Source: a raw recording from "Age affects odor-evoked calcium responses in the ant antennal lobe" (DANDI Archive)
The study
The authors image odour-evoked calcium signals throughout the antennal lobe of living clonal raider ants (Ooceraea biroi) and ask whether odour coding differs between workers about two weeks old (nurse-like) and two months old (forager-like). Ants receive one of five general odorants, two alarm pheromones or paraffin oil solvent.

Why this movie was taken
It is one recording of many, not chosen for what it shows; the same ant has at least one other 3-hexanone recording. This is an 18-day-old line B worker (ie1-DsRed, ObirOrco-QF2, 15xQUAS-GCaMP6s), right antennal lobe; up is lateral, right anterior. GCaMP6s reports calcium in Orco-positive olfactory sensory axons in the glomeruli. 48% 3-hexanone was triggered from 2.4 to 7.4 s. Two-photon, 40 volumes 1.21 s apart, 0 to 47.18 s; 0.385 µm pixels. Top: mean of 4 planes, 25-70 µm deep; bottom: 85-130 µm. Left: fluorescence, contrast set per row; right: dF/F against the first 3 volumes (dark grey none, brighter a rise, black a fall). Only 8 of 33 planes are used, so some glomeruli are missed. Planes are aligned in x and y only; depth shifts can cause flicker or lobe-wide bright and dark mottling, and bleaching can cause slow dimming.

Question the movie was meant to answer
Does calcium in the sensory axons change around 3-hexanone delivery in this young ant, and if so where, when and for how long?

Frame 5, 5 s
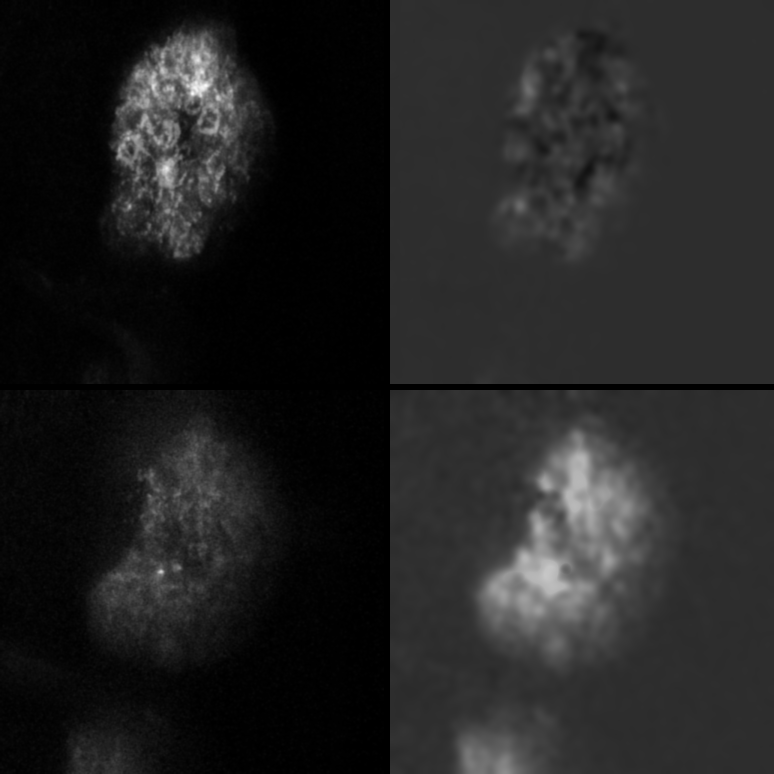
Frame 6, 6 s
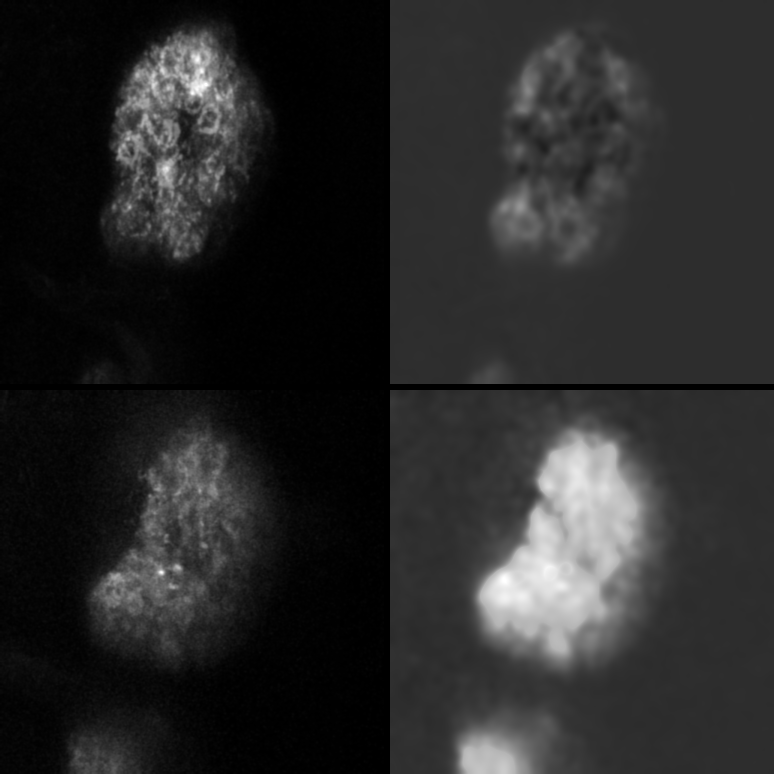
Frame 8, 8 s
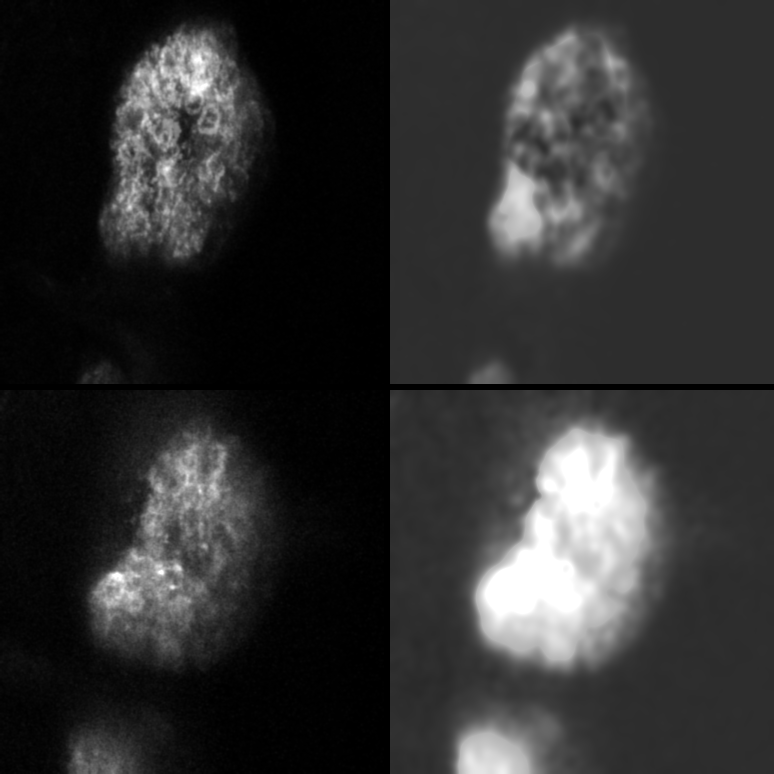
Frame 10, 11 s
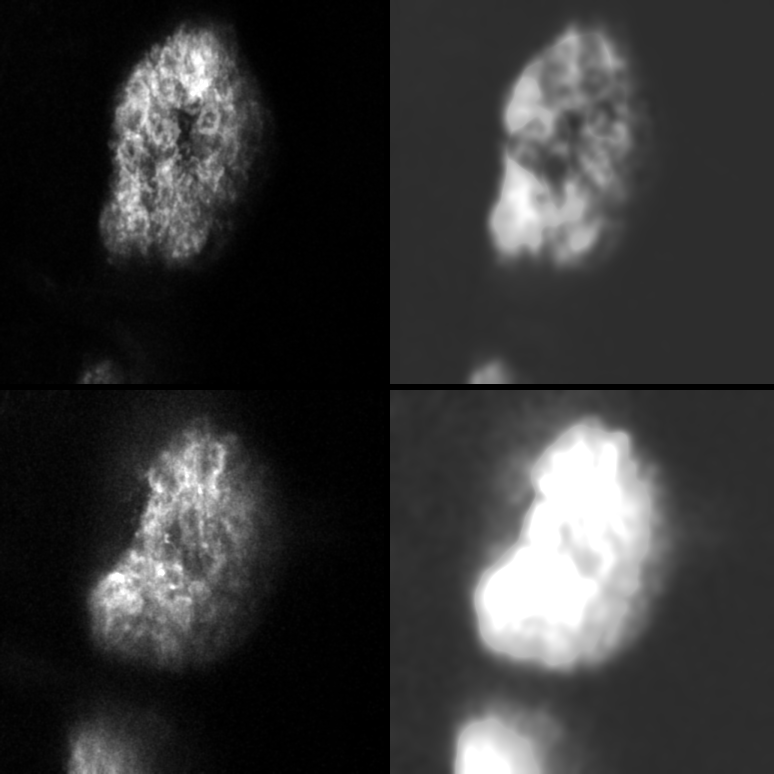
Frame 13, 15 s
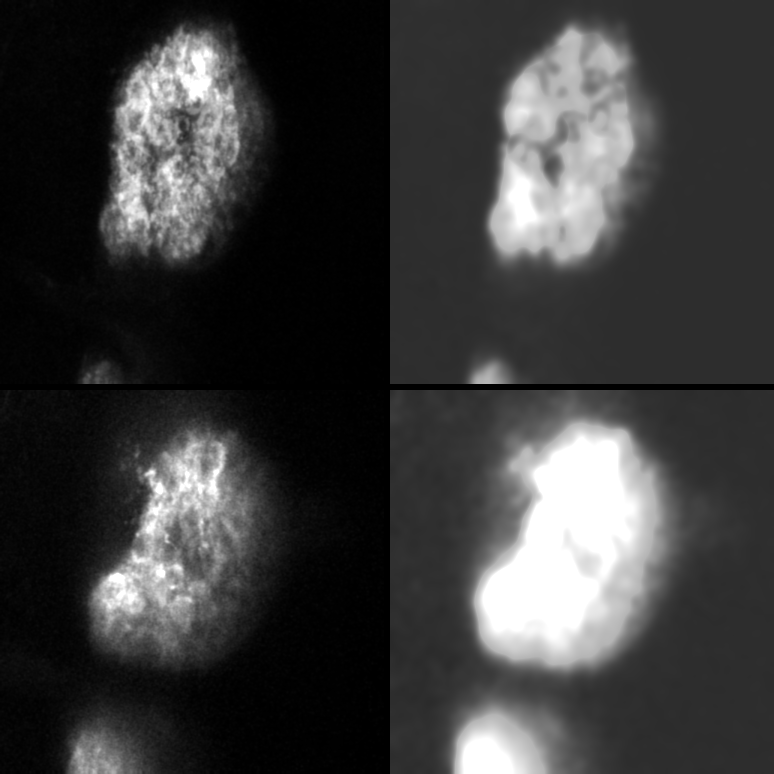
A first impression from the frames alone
Axonal calcium climbs for about 6 s after the valve closes and takes tens of seconds to decay. Seen in frames: the deep rise is clear at 4.8 s, grows past valve closure at 7.4 s, peaks near 13 s by the earlier measurements, and is incomplete at 47 s. Established knowledge: GCaMP6s decay can prolong a signal but does not readily make it keep rising for 6 s. Inference: calcium entry probably continues after the command ends. Possible causes are odour held in tubing, cuticle or sensillum lymph, receptor-neuron afterdischarge, or slow calcium extrusion after intense firing. Lag and broad shape recur in this ant's second 3-hexanone recording, so displacement alone cannot explain it.

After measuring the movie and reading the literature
Ant smell signals peak after odour valve closes
In all four recordings examined from three young clonal raider ants given a strong 5-second puff of 3-hexanone, calcium in the smell-nerve endings kept rising for roughly 3 to 9 seconds after the listed valve closure and faded slowly; why is untested, but late and lingering odour plus slow calcium clearance is the most ordinary explanation.

First, what could not be tested: odour at the antenna, spikes, solvent, other doses and old ants. The cause is therefore open.

What is seen is solid. In the main movie deep-slab calcium starts up 1.2-2.4 s after the 3-hexanone trigger, is at dF/F 2.39 just before the listed valve closure, reaches 5.13 at 13.3 s and is 0.85 at 47 s. All 4 of 4 3-hexanone recordings, from 3 of 3 ants, peak after closure: 13.3, 15.7, 10.9 and 16.9 s. Of the image blocks that respond, 317 of 318 peak later than 8.5 s. The signal is incomplete at 47 s in 3 of 4 recordings; one ant recovers fully. The posteromedial maximum is clear in this ant only.

The brain moves in depth and four planes are averaged, so the late dorsal mosaic and the exact uniformity should not be trusted, but neither can produce a several-fold rise seen in the summed slabs.

How far does slow GCaMP6s go? A rectangular 5 s drive with one clearance step must stop rising by about 9.7 s. That fails in 3 of 4 recordings and is nearly adequate in the fourth, where it misses by one volume. So in most recordings something else is added: either the effective drive lasts 10-14 s or a second slow stage precedes clearance. The fits cannot say whether that stage is chemical or cellular.

I favour late, lingering odour plus slow clearance, at about 65%. Timing within a movie is shared and does not depend on amplitude, and delivered odour often departs from valve commands. But evidence also runs against it. A 4-methyl-3-heptanol glomerulus in another ant begins about 5 s after the trigger yet is at 96% of its peak by 9.7 s, so it shows delay without smear. The labelled neighbouring structure peaks 3.6 s earlier in one recording and 6 s later in another (noisy). Afterdischarge therefore remains possible; sustained firing and presynaptic calcium are known in flies at high intensity.

The source paper already works with this time course. It takes frames 9-14 as the peak, sums frames 6-40, and captions describe traces with a 5 s odour bar; it reports the broad young-ant response and a slower decline in one glomerulus of old ants. In the passages read it does not discuss the rise after closure. The nearest outside result is PMC4994068.

Verdict: real and repeatable in these three ants, of a known kind, with the mechanism undecided until odour at the antenna and spikes are recorded.

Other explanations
(a) Receptor-neuron afterdischarge or continued calcium entry after odour has left, about 15%. For: longer drive fits better; sustained firing and presynaptic calcium occur in flies at high intensity; the sparse 4-methyl-3-heptanol response rises for a shorter time. Against: would need to grow for 3-9 s after closure almost everywhere in step. Untested.

(b) True 5 s pulse with slow calcium clearance and GCaMP6s only, about 12%. For: explains slow decay, and nearly fits 1 of 4 recordings once a transit delay is allowed. Against: fails on peak time in the other 3.

(c) Depth shift or swelling, about 3% as main cause. For: similarity falls and puncta enter. Against: the summed slabs still rise and peak at 14.5, 16.9, 10.9 and 16.9 s; the 4-methyl-3-heptanol movie has comparable late structural change (0.54) yet dims. The propionic movie is steadier (0.69-0.84) so is a weaker control. Motion does distort the late maps.

(d) Indicator saturation, about 3% as main cause; may broaden the top in 16042183 (dF/F 8.4, flat 13-20 s). Any static monotonic saturation cannot move the peak later.

(e) Trigger error, about 2%: a 0.6 s discrepancy exists, too small.

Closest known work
Nearest opened outside the source: PMC4994068 (passages). Same: fly receptor axons, presynaptic calcium (GCaMP6f) is dramatically sustained at high odour intensity while presynaptic voltage falls back; odour checked by PID. Different: 1 s pulses, one glomerulus, metrics 1.5 s after pulse, fly.

PMC11265976 (source, opened): same data; already uses a late peak window and plots traces.

PMC5960692 (passages): prolonged post-odour calcium in Orco axons with PID-checked pulses; most positive responses fall quickly.

PMC6890726 (passages) and PMC12758820 (passages): odorant-dependent slow rise and decay of delivered odour; PMC12758820 adds that the PID itself distorts the least volatile compounds. Neither shown to cover 3-hexanone in the passages read.

PMC6038709 (passages): Na/Ca exchange shapes calcium recovery in fly receptor neurons.

PMC2841603 (Camponotus): listing only. PMC10334690: not in the open collection, unchecked.

Left as new: only the measured lag and decay across the lobe slabs in these three ants. No new mechanism.

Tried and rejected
Display clipping, mask choice (three masks) and depth motion were tested and rejected as main causes.

Projection and averaging: each slab averages 4 of 33 planes and a volume takes 1.21 s, which can blur glomeruli together, exaggerate uniformity and shift timing by about one volume. It cannot create a several-fold rise continuing 3-9 s. No single-plane traces were available. The clip holds all 40 volumes, so no excerpting, but it ends before recovery in 3 of 4.

Amplitude-dependent slowing within a movie was not found. Across ants the weakest response is earliest and the strongest latest, but the same-ant pair runs the other way. In one recording peak time varied with position (r 0.42 with y).

The propionic movie has one patch, picked as its maximum, rising to 0.4 by 8.5 s and staying near 0.45. Selected and drift-prone, so not used.

One-stage drive was rejected on timing in 3 of 4, marginal in the fourth. Two-stage constants are not unique and are not physiology.

